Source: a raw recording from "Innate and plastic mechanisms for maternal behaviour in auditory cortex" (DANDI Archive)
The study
Mouse pups away from the nest emit ultrasonic distress calls, and virgin females can learn to retrieve them while co-housed with a mother and litter. The authors imaged calcium in excitatory or inhibitory neurons of the auditory cortex of female mice during pure tones, recorded pup calls and calls morphed in tempo, to ask how much of the sensitivity to calls is innate and how experience and oxytocin shape it.

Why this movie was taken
It is one of many recordings made to compare responses between sounds, animals and stages of experience. This C57BL/6 virgin was co-housed while slowed pup calls were played and imaged 24 h after she first retrieved pups. Prototypical calls (most common interval between syllables) were played; sound times are not stored. One grey panel: in vivo two-photon imaging of a calcium indicator (type not recorded) in excitatory neurons; a cell brightens as calcium rises with firing. The clip is raw frames 588-821 of 1220, 0.256 s apart, 0 to 58.11 s on its own clock. A 7-frame running mean (1.8 s) and smoothing blur brief events; fine flicker is photon noise. Contrast is fixed; motion and bleaching are uncorrected. Scale unknown; the picture may be rotated or mirrored.

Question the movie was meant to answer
Does fluorescence of excitatory cells change during the recording, and if so, where, when and for how long?

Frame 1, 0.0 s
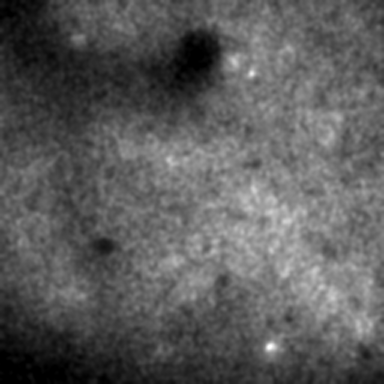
This is a patch of auditory cortex in a living virgin female, imaged a day after she first retrieved pups. Its excitatory neurons carry a calcium indicator. When such a cell fires, voltage-gated channels admit calcium, the indicator binds it and fluorescence jumps, then decays over roughly a second or more as pumps clear the ion. The dense haze between the cell bodies is neuropil, the mesh of dendrites and axons, which also reports pooled input. In other work, responses in auditory cortex to natural sounds are sparse and differ widely even between neighbouring neurons, and oxytocin makes responses to ultrasonic calls more reliable in mothers by coordinating excitation and inhibition (PMC5830453); the recording asks whether prototypical calls recruit such cells here.

At the start most of the population sits near resting calcium. Somata barely stand out from the neuropil, and a few show as faint rings around a dim centre, as expected when the indicator is kept out of the nucleus. Blood vessels, which hold no indicator and absorb light, probably make the large dark trunk and the smaller round gaps. One compact spot near the dim margin is far brighter than its surroundings, with a weaker pair beside the large vessel. A single frame cannot tell whether these are firing cells, small processes or constantly bright, indicator-filled or autofluorescent bodies; only a rise and decay would show activity.

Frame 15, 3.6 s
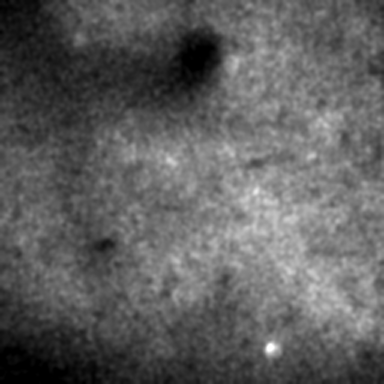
The compact bright body near the dim margin goes through a calcium transient, so it is an active neuron or process rather than a constantly bright, filled body. Its core is already much brighter by 0.5 s, mostly saturated on the fixed contrast from then to about 3 s, and falling at 3.6 s, when it is still above its starting level. Spikes probably let calcium in quickly, with pumps and buffers removing it more slowly; saturation hides the peak and the running mean stretches both phases. Its neighbours, the vessels and the fine texture stay in place, which argues against a shift in focus. Without sound times, a call response and spontaneous firing are equally possible.

Beside the large vessel, the smaller spot sinks gradually into the neuropil by about 4 s while the body next to it keeps its brightness, so a small process clearing calcium is likelier than movement. From about 2 s the neuropil across the field brightens by about 6%. Pooled dendritic and axonal activity is a likely cause, although a change in blood volume or light reaching the tissue could look similar.

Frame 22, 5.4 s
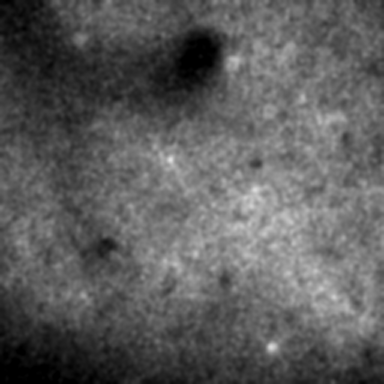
The active neuron or process near the dim margin keeps clearing calcium and starts no new burst. Between 3.6 and 5.4 s it loses about a third of its excess over the neuropil, a slow steady decline in keeping with pumps and buffers drawing down the load left by its first transient. Its faint shoulder, bright during that transient, is already almost gone by about 4 s, so it may be a process of the same cell emptying faster, or the glow around a very bright core.

The small spot beside the large vessel lies at neuropil level from about 4.1 s, while the rounder body next to it stays steady. The small mid-field vessel gap looks more compact, but its outline varies no more than photon noise would make it, and the tissue shows no detectable shift. The mild neuropil brightening that peaked near 3.8 s ebbs by about 3% over the same time. A brief wave of pooled input could do this, but so could an optical or blood-volume change. No second clear transient appears in any cell.

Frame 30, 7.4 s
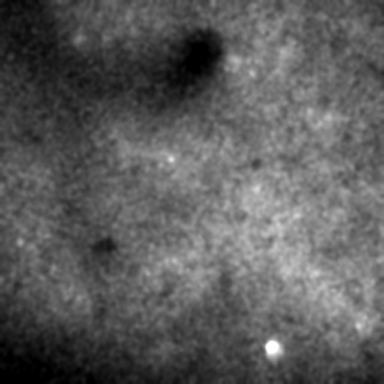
The active body near the dim margin enters a second, strong calcium rise, probably from another burst of spikes. It is still low at 5.6 s, clearly brighter by 6.1 s, and keeps climbing until about 7.2 s, with little further change by 7.4 s. Its centre saturates on the fixed contrast from about 6.7 s, so the true peak is hidden. The staged climb could reflect repeated spiking, but the running mean would also stretch a single abrupt rise. Its faint shoulder returns with the rise, as expected if it belongs to the same cell, or is light spread from its core.

The small spot beside the large vessel brightens almost together with it, from neuropil level at 5.1 s to a clear spot by 6.1 s. The body next to that spot and the surrounding texture do not change in step, so a local calcium rise in a small process is likelier than refocusing. A shared input could drive both, but one coincidence is weak evidence. The surrounding neuropil stays nearly level and no other cell shows a comparable rise, so activity remains sparse, and its link to a call stays unknown.

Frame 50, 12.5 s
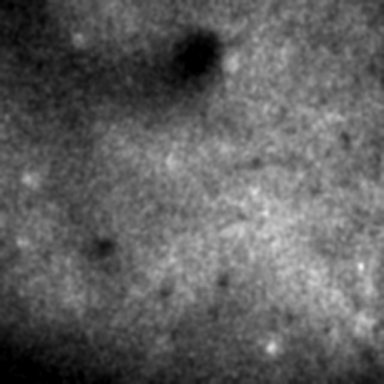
The active neuron or process near the dim margin stops gaining calcium and slowly clears it, completing its second transient. It stays largely saturated until almost 9 s, is shrinking toward a dimmer core by 9.2 s, and keeps falling through 12.5 s, when it remains brighter than its surroundings. This tail is longer than the first transient's, which fits a larger calcium load or continued spiking, with pumps and buffers taking longer to restore rest.

The small spot beside the large vessel dips near 8.2 s, brightens again from about 8.7 s, peaks near 10.2 s and fades by 12.3 s. With nothing else moving in or out of focus, this is probably another calcium transient in a small process.

From about 11.3 s another compact spot rises near the field's edge, and from about 11.8 s a rounded soma brightens on the opposite side. The neuropil across the field climbs by about 5% at the same time. Two distant bodies and the neuropil rising together suggest a brief episode of shared input, but optical or blood-volume changes could contribute to the neuropil part.

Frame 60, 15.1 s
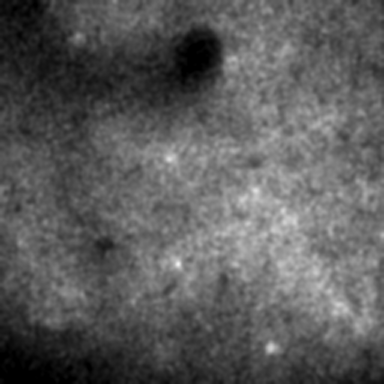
The two bodies that had just become active return toward rest, completing short calcium transients on opposite sides of the field. The compact edge spot is still at its peak at 12.8 s, dim by 13.3 s and lost by about 13.8 s; the rounded soma holds to 13.3 s and fades by 14.3 s. Each was raised for only about 2 to 3 s, close to the averaging time, so the underlying events may have been briefer still. The later fall of the soma fits slower clearance from a larger cell body.

The field-wide neuropil brightening peaks near 13 s and ebbs by about 15 s, so pooled input may have risen and fallen with these cells.

A different compact spot switches on in the mid-field from about 13.8 s and is still rising at 15.1 s. The vessels and texture hold steady, so a calcium rise in a small soma or process is the likelier reading. The active neuron or process near the dim margin stays modestly above its surroundings, with no third clear transient.

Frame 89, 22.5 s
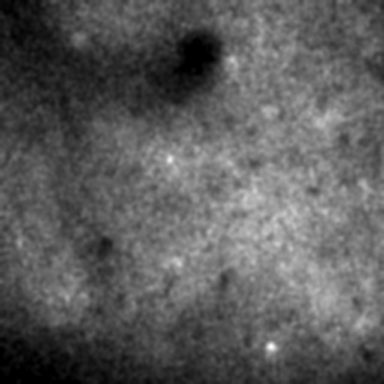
The active neuron or process near the dim margin loads calcium a third time, probably through another burst of spikes. It first clears the remainder of its second transient, sinking close to the surrounding neuropil by 18.9 s. It is a small, faint point at 20.0 s, steeply brighter by 20.5 s, saturated at its core by 21.2 s and slightly dimmer at 22.5 s, so entry is again faster than the clearance just beginning. Its three rises are unevenly spaced, about 6 s and then 14 s apart, so they show no simple rhythm. Without sound times, they cannot be tied to calls.

The mid-field spot that switched on earlier stays active for several seconds. It peaks near 15.4 and 17.2 s, fades into the neuropil by 18.9 s and brightens again, more weakly, around 22 s. Repeated rises at one place, while the surrounding texture stays put, fit intermittent calcium entry better than refocusing. The two bodies rise and fall at different times, so they are not simply driven together. The neuropil varies by only about 3%, so no field-wide rise accompanies the third transient.

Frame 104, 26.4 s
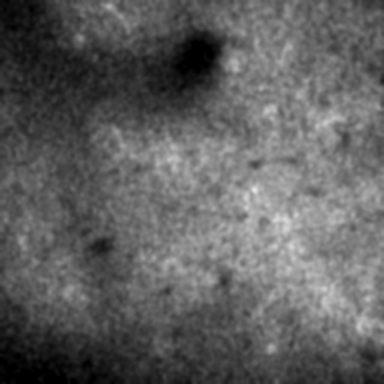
The active neuron or process near the dim margin clears its third calcium load, with no sign of a further burst. It is still bright at 23.0 s, much dimmer by 23.8 s and only a faint point by about 25 s. This decline is quicker than after the second transient, which fits a smaller calcium load or a shorter burst.

A different compact spot near mid-field, faintly visible before, brightens from about 23.5 s, stands out from 24.6 to 25.6 s, and is weaker by 26.4 s. Its swing is only a little larger than photon noise, so a small calcium transient is possible but unproven. The mid-field spot that had rebrightened near 22 s is back in the neuropil by about 23 s.

Near 26 s a fine branching neurite at the field's edge, beyond the dark trunk, starts to brighten. The neighbouring texture stays in place, so calcium is probably entering a dendrite rather than a new layer coming into view. The neuropil rises by about 3% over the interval, too gently to show a burst of shared input.

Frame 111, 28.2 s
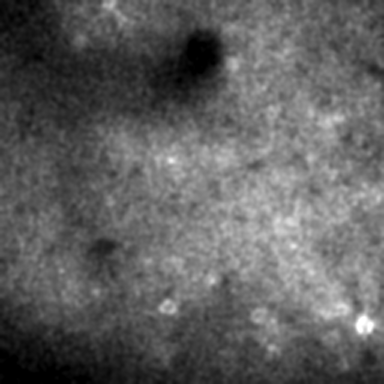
Several cells along the dim margin become active within about 2 s, led in strength by a neuron at the field's edge. Its soma is a faint ring at 26.4 s, brightens from about 27.1 s and is partly saturated and still climbing at 28.2 s. Its dim centre fits an indicator kept out of the nucleus, marking it as a cell body. It seems larger than the compact body that fired earlier and is a different neuron.

A spot beside a small vessel gap rises from about 26.4 s, peaks near 27.6 s and is falling at 28.2 s. The branching neurite at the opposite edge peaks at about the same time. Ring-shaped somata also appear near the compact margin body, and an isolated ring farther along climbs steeply after 27.4 s. The neuropil on the edge neuron's side brightens by several per cent. Calcium entering many elements together, probably from shared excitatory input, explains this better than refocusing, because vessels and texture do not change and no bodies dim in exchange. The compact margin body itself stays quiet, so recruitment is selective. No sound time links it to a call.

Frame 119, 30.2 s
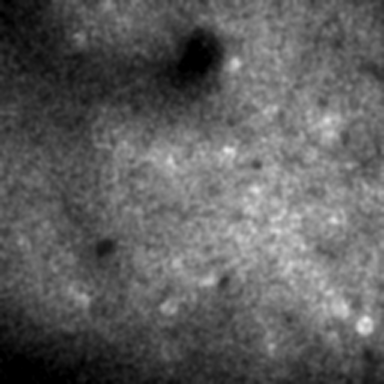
The edge neuron reaches the peak of its calcium load and then begins to lose signal. Most of its soma is saturated from about 28.7 to 29.7 s, hiding the true maximum, and by 30.2 s it is a bright ring around a dimmer centre again. The ring's return in the same place confirms a cell body, with indicator mostly outside the nucleus. Pumps and buffers are probably clearing calcium after the burst; the drop looks abrupt after 29.7 s partly because saturation hides the earlier decay.

The isolated ring farther along the margin is a second firing neuron. It climbs to a clear peak near 29.2 s and loses more than half of its excess by 30.2 s, rising and falling about half a second ahead of the edge neuron. Its smooth course against a steady background fits a calcium transient far better than movement.

A mid-field body gains brightness steadily from about 28.5 s, and a small spot on the far side peaks between 28.4 and 29.2 s, so the episode spreads beyond the margin. The neuropil meanwhile eases back by about 2%. Nearby cells may share input, but each rises on its own schedule.

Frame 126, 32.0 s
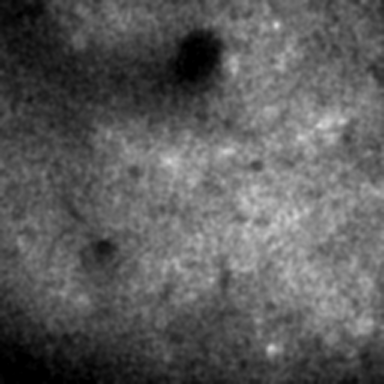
The edge neuron finishes clearing its burst and returns close to its resting brightness. It fades clearly by 31.2 s and is a pale, diffuse patch at 32.0 s, as expected when pumps remove calcium and the soma sinks back into the neuropil. The isolated ring also falls to neuropil level by about 31.2 s, so both margin neurons end their transients together.

Activity passes to other, smaller elements. The spot beside the vessel gap brightens a second time, peaking near 30.5 s. A soma on the far side is distinct from 30.7 to 31.5 s, a compact mid-field body peaks near 31.5 s, and a tiny spot beyond the large vessel is still bright at 32.0 s. Each is brief and local while the texture around it stays in place, so small calcium transients are likelier than refocusing, though the averaging blurs their true lengths.

The compact active body near the dim margin, the one that fired three times earlier, brightens from a faint point at 30.2 s to a clear spot by 31.2 s and holds to 32.0 s. A few spikes could cause this modest rise. The neuropil shows only a small ripple.

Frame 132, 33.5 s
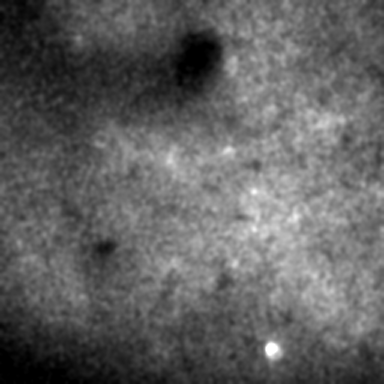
The active neuron or process near the dim margin loads calcium a fourth time, now unmistakably, probably through a new burst of spikes. It climbs steeply from 32.0 to 32.5 s, is saturated across much of its core by about 32.8 s and stays so to 33.5 s, so its true peak is hidden and clearance is not yet visible. The modest brightening at 31.2 to 32.0 s was probably weaker early firing that ran into this burst. The rise follows the third by about 12 s, so the intervals so far are about 6, 14 and 12 s, and no call can be assigned.

The edge neuron's soma sinks into the neuropil, and the tiny spot beyond the large vessel fades as its transient ends. From about 33 s the neuropil across the field brightens, gaining roughly 5% by 33.5 s, and several compact mid-field spots start to emerge with it. The margin body began its climb about a second earlier, so it could have fired independently or been an early part of a wider rise in activity. Vessels and texture hold still, which makes refocusing an unlikely cause.

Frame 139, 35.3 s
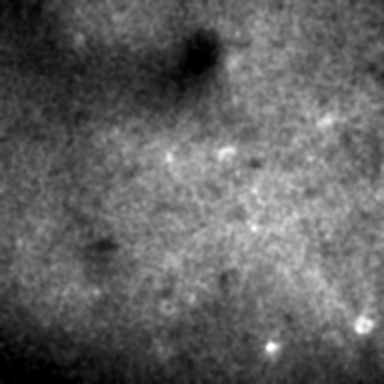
Activity rises across the whole field, and the edge neuron loads calcium a second time within it, about 7 s after its first rise began. The neuropil peaks near 34.3 s, about 9% above its level two seconds earlier and most strongly in the mid-field. In other cortex, neuropil signals vary together over at least 200 micrometres (PMC5519560), so shared synaptic input is a likely cause, although a change in blood volume or light could add to it.

The edge neuron's soma is almost invisible at 33.8 s, a faint ring by 34.0 to 34.3 s, and brightens steeply to a partly saturated ring around a dimmer centre by 35.3 s, probably through a burst of spikes. One mid-field spot peaks at 34.3 to 34.8 s and then weakens, and a broader mid-field body also brightens; both are probably local calcium rises riding on the shared one.

The active body near the dim margin meanwhile clears part of its fourth load, shrinking to a smaller bright core after 34.3 s. It rose about 2 s before the edge neuron, so a single common trigger remains unproven.

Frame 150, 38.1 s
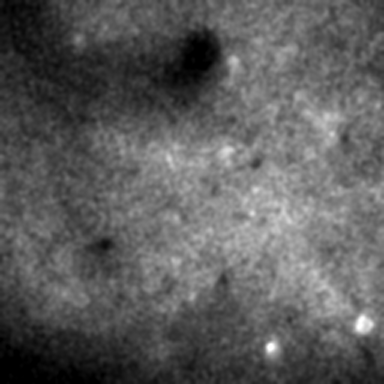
The edge neuron holds a high calcium load for almost 3 s, longer than the brief plateau of its first transient, so it is probably still spiking and not simply clearing one burst. Its ring brightens further after 35.8 s, peaks near 37.6 s as the dim centre largely fills in, and is only slightly lower at 38.1 s. The filled centre does not show indicator entering the nucleus: bright cytoplasm above and below it would look the same when the cell is this active.

The active neuron or process near the dim margin also stops clearing. It regains some brightness from 35.3 to 37.4 s and keeps an intense core to 38.1 s, which suggests renewed or continued firing, although no distinct fifth rise is visible. Both remain active together, but a shared drive is unproven.

One mid-field spot is back in the neuropil by about 36.4 s, its transient over, while the broader mid-field body stays raised. The isolated margin ring that fired near 29 s is weakly visible again, as if gaining a little calcium. The field-wide neuropil rise subsides, from nearly 5% above its usual level to about 1%, so these few cells outlast it.

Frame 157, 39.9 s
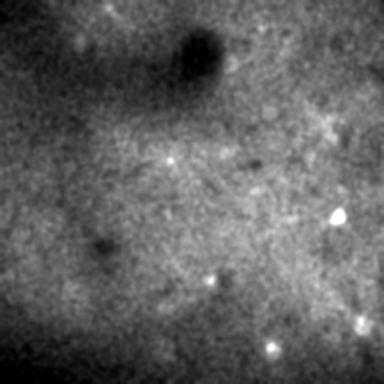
A third neuron, in the mid-field toward the edge neuron's side, fires what is probably a strong burst. Its site is barely distinguishable from neuropil through 38.9 s, holds a bright compact body by 39.4 s and is saturated by 39.7 to 39.9 s. That is steep even after time averaging, so the underlying calcium entry is probably large. Nearby texture and vessels stay in place, which makes a constantly bright body drifting into focus unlikely.

It does not fire alone. A small spot beside a vessel gap, which had brightened near 27 and 30 s, rises at the same moment and is strong by 39.9 s. The branching neurite at the opposite edge also brightens again. The active body near the dim margin dips until about 38.9 s and then regains its saturated core, so it probably adds another burst to a load it never fully cleared. The neuropil across the field gains about 4% from 38.4 to 39.9 s. These near-simultaneous rises suggest a shared input to a few cells.

The edge neuron ends its long plateau, returning to a dimmer, uneven ring, probably through calcium clearance.

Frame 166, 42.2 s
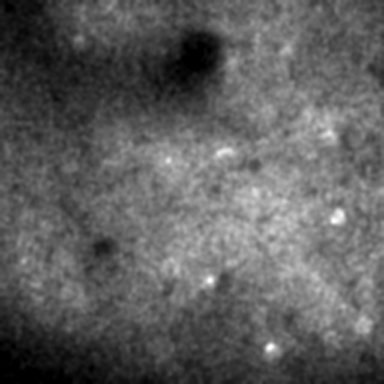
The third neuron, in the mid-field, passes its calcium peak and begins clearing the load, which strengthens the case that it really fired. Its body stays saturated to about 41.2 s, shrinks at 41.5 s and by 42.2 s is an uneven, still bright body in the same place. The rise took well under a second but the fall is slower and unfinished, as expected when spikes admit calcium quickly and pumps remove it gradually.

The spot beside the vessel gap follows a similar course, peaking near 40.7 s and losing about a fifth of its excess by 42.2 s, so it too is probably an active cell or process and not a constantly bright body. The branching neurite at the far edge also peaks near 40.7 s and declines. The active body near the dim margin loses some of its load after 40.7 s, and the edge neuron keeps dimming to a pale soma with no new burst.

A short curved mid-field segment gains brightness as the others fall, so it runs on its own schedule. The neuropil peaks near 40.7 s, about 5% above its usual level, and ebbs by 42.2 s, consistent with a brief shared drive that has ended.

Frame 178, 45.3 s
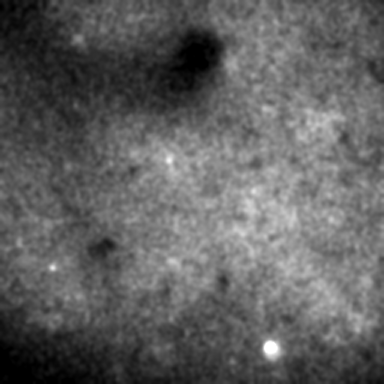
The active neuron or process near the dim margin begins a strong fifth calcium rise, probably from a new burst of spikes. It first loses part of its earlier load, falling to a dimmer, unsaturated spot at 44.3 s that never reaches rest, then brightens by 44.8 s and is saturated and broader at 45.3 s. Its immediate surroundings change far less during this climb, so calcium entry explains it well. The rise follows the fourth by about 12 s, close to the preceding interval, but two similar gaps do not establish a rhythm or a link to calls.

The third neuron sinks to a faint ring by 43.3 s and into the neuropil by about 44 s. The spot beside the vessel gap, the curved segment and the edge neuron's soma fade over the same second or two. Because they were active in the same episode and the tissue shows no detectable shift, their common decline is probably calcium clearance after a shared drive ended.

A tiny far-side spot rises from 44.5 s and is still climbing at 45.3 s, and the neuropil gains about 4% from 43.0 to 45.3 s, so another, weaker field-wide rise accompanies the margin body's burst.

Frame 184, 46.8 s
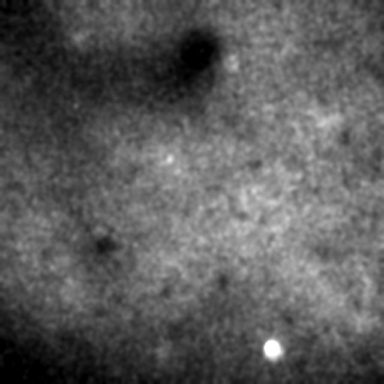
The active neuron or process near the dim margin holds its fifth calcium load at a high level, probably because it keeps spiking and calcium entry at least matches removal by pumps. Its body stays saturated from 45.3 to 46.8 s and broadens slightly by about 46.1 s, and its faint shoulder is brighter than in any earlier transient, which fits an unusually large load. The saturation hides the true peak, and a small calcium decline could also go unseen. Slow indicator decay and the running mean could prolong the plateau, so sustained firing is likely but not proven.

The tiny far-side spot peaks near 46.1 s, halves by 46.6 s and is nearly lost by 46.8 s. It was raised for only about 2 s, little more than the averaging time, so it is probably a brief calcium transient in a small process. The body beside the large vessel and the mid-field vessel show no change beyond photon noise.

The third neuron shows no renewed rise. The neuropil falls back by about 5% after its peak near 45.3 s, so strong activity is again confined to one cell or process.

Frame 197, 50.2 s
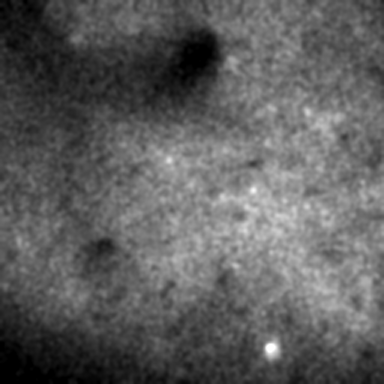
The active neuron or process near the dim margin slowly clears its fifth calcium load, with entry probably now falling below removal by pumps. Its saturated core narrows from about 47.4 s and is clearly smaller by 49.2 to 50.2 s, yet it stays intense, a far slower loss than after the third transient. Its faint shoulder fades more fully, to about a quarter of its brightness at 47 s, so a thinner process may be clearing first, or light spread from the core may be shrinking with it. A larger load or scattered continuing spikes would explain the long tail, and saturation hides how far calcium has really fallen.

Elsewhere the tissue is at its quietest for some time. The neuropil sinks to a low near 48.4 s, about 7% below its recent peak, and the edge and third neurons show no renewed rise. It begins to recover after 49.2 s. A compact mid-field spot looks more distinct from 49.7 s, but its change is within photon noise, and a second spot beside it only begins to rise at about 50.2 s. One long-loaded cell in an otherwise quiet field is the clearest case here of activity that does not follow the shared signal.

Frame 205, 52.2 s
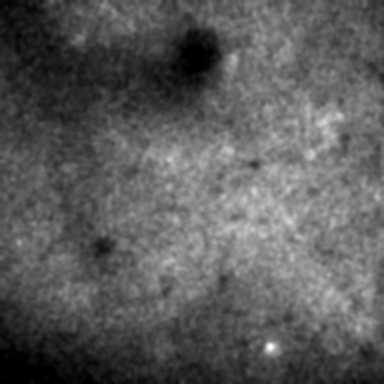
Activity rises across the field again while the active neuron or process near the dim margin keeps clearing its fifth load. The neuropil climbs to a peak near 51.2 s, about 9% above its low near 48.4 s, and falls back within about a second. The gain is uneven, strongest in the mid-field and on the side away from the edge neuron. That pattern suggests a wave of shared synaptic input to part of the patch more than a uniform change in illumination, though blood-volume effects are possible.

A compact mid-field spot lights up within this wave. It is distinct by 50.4 s, brightest from about 50.7 to 51.5 s, weak by 52.0 s and nearly gone by 52.2 s. Its fainter neighbour changes little more than noise. A brief calcium transient in a small soma or process is the likely cause, and the running mean probably stretches it. A faint strand seems to join the two, so they may be parts of one neurite.

The margin body's core shrinks steadily from 50.2 to 52.2 s with no renewed rise, so the shared rise does not recruit it. The edge and third neurons also stay quiet.

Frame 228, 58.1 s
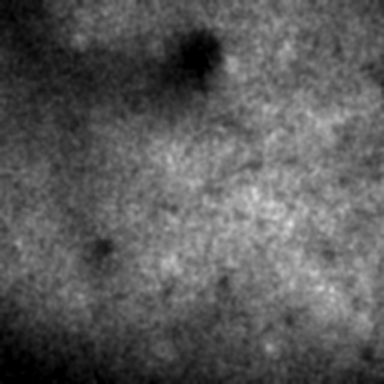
The active neuron or process near the dim margin finishes clearing its fifth calcium load, probably because firing has dropped and pumps now outpace entry. It loses most of its remaining brightness between 52.2 and 54.3 s, then stays a weak spot to 58.1 s with no sixth burst. This transient lasted about 9 s, among its longest, which fits prolonged spiking better than one brief burst.

The third neuron's site brightens again, more weakly, from about 54.8 s, peaks near 56.3 s at about half its earlier excess and is back in the neuropil by about 57.5 s. A modest second firing is likely, as the body reappears in the same place. Another body, in the mid-field on the far side, rises from about 54.5 s, peaks near 55.8 s and fades by about 57 s. The short curved mid-field segment, probably a neurite, is distinct from 54.3 to 56.1 s and weakens afterwards, at the place where it was active before. These three overlap, so they may share input, though each differs in timing.

The neuropil recovers by only a few per cent from a low near 53 s, without a sharp peak, so this late activity is local and weak.

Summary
Excitatory neurons in this patch of auditory cortex report firing as calcium enters during spikes, binds the indicator and is then cleared by pumps and buffers. Most cells stayed near rest within a glowing neuropil, while a few fired strongly. One compact neuron or process near the dim margin produced five transients. They peaked near 1.5 s, 7 to 8 s, 21 s, 33 to 34 s and 45 to 47 s, with quick rises and slower falls; it was only a weak spot at 58.1 s. A neuron at the field's edge rose from about 27 s, returned near rest by 32 s, then rose again from about 34 s, stayed high to 38 s and faded by about 43 s. An isolated ring-shaped neuron along the margin fired once, peaking near 29 s. A third, mid-field neuron lit up by 39.4 s, had nearly vanished by 43.8 s, and brightened weakly again near 56 s. Smaller bodies and neurites flared for 2 to 4 s. The neuropil was not silent: it rose and fell by about 5 to 9%, most clearly near 34 and 51 s. The tissue showed no detectable shift, and vessel outlines changed no more than photon noise.

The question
Yes, but the movie answers only partly. The compact margin body clearly changes at one place while its neighbours stay steady. Its transients last from about 3 s to about 12 s, the fourth with partial rebrightening near 37 and 39 s (bright at 0.0 s, modest at 15.1 and 32.0 s, bright at 42.2 s, weak at 58.1 s). The edge neuron was raised for about 4 s and then about 8 to 9 s, the isolated ring for about 3 s, and the third neuron for about 4 s and then, weakly, 2 to 3 s (bright at 42.2 s, absent at 32.0 and 58.1 s). A spot beside a vessel gap rose near 27, 30 and 40 s. The field-wide neuropil rises lasted about 2 to 4 s. They are probably pooled activity, but blood volume or light could contribute. Saturation hides peaks, averaging stretches durations, and without sound times no change can be assigned to calls.

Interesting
1. The margin body fires repeatedly, at intervals of about 6, 14, 12 and 12 s, with very different decay lengths. It may have unusually high excitability or receive strong recurrent input. I am confident it recurs, but not of its identity or cause. A z-stack, silent trials and cell-attached recording would test this.

2. Many elements rose together between about 26 and 30 s: the edge neuron, the isolated ring, other margin somata, the gap spot and a neurite at the opposite edge. The third neuron, the gap spot, that neurite and the margin body also rose within about a second near 39 s. They could share input or a brief active network state; confidence is moderate, since two episodes are few. Correlating deconvolved traces across all frames against time-shuffled controls would test coupling.

3. Neuropil brightened across much of the field near 13, 27, 34, 40, 45 and 51 s, and individual cells often fired within those rises, but the margin body's second and third transients had no such partner. In visual cortex, neuropil signals are coherent over at least 200 micrometres and depend on brain state (PMC5519560). Arousal, calls or blood-volume changes could drive the rises here; confidence in their cause is low. Aligning them to sound times, pupil size and running, with a calcium-independent reference fluorophore, would separate these.

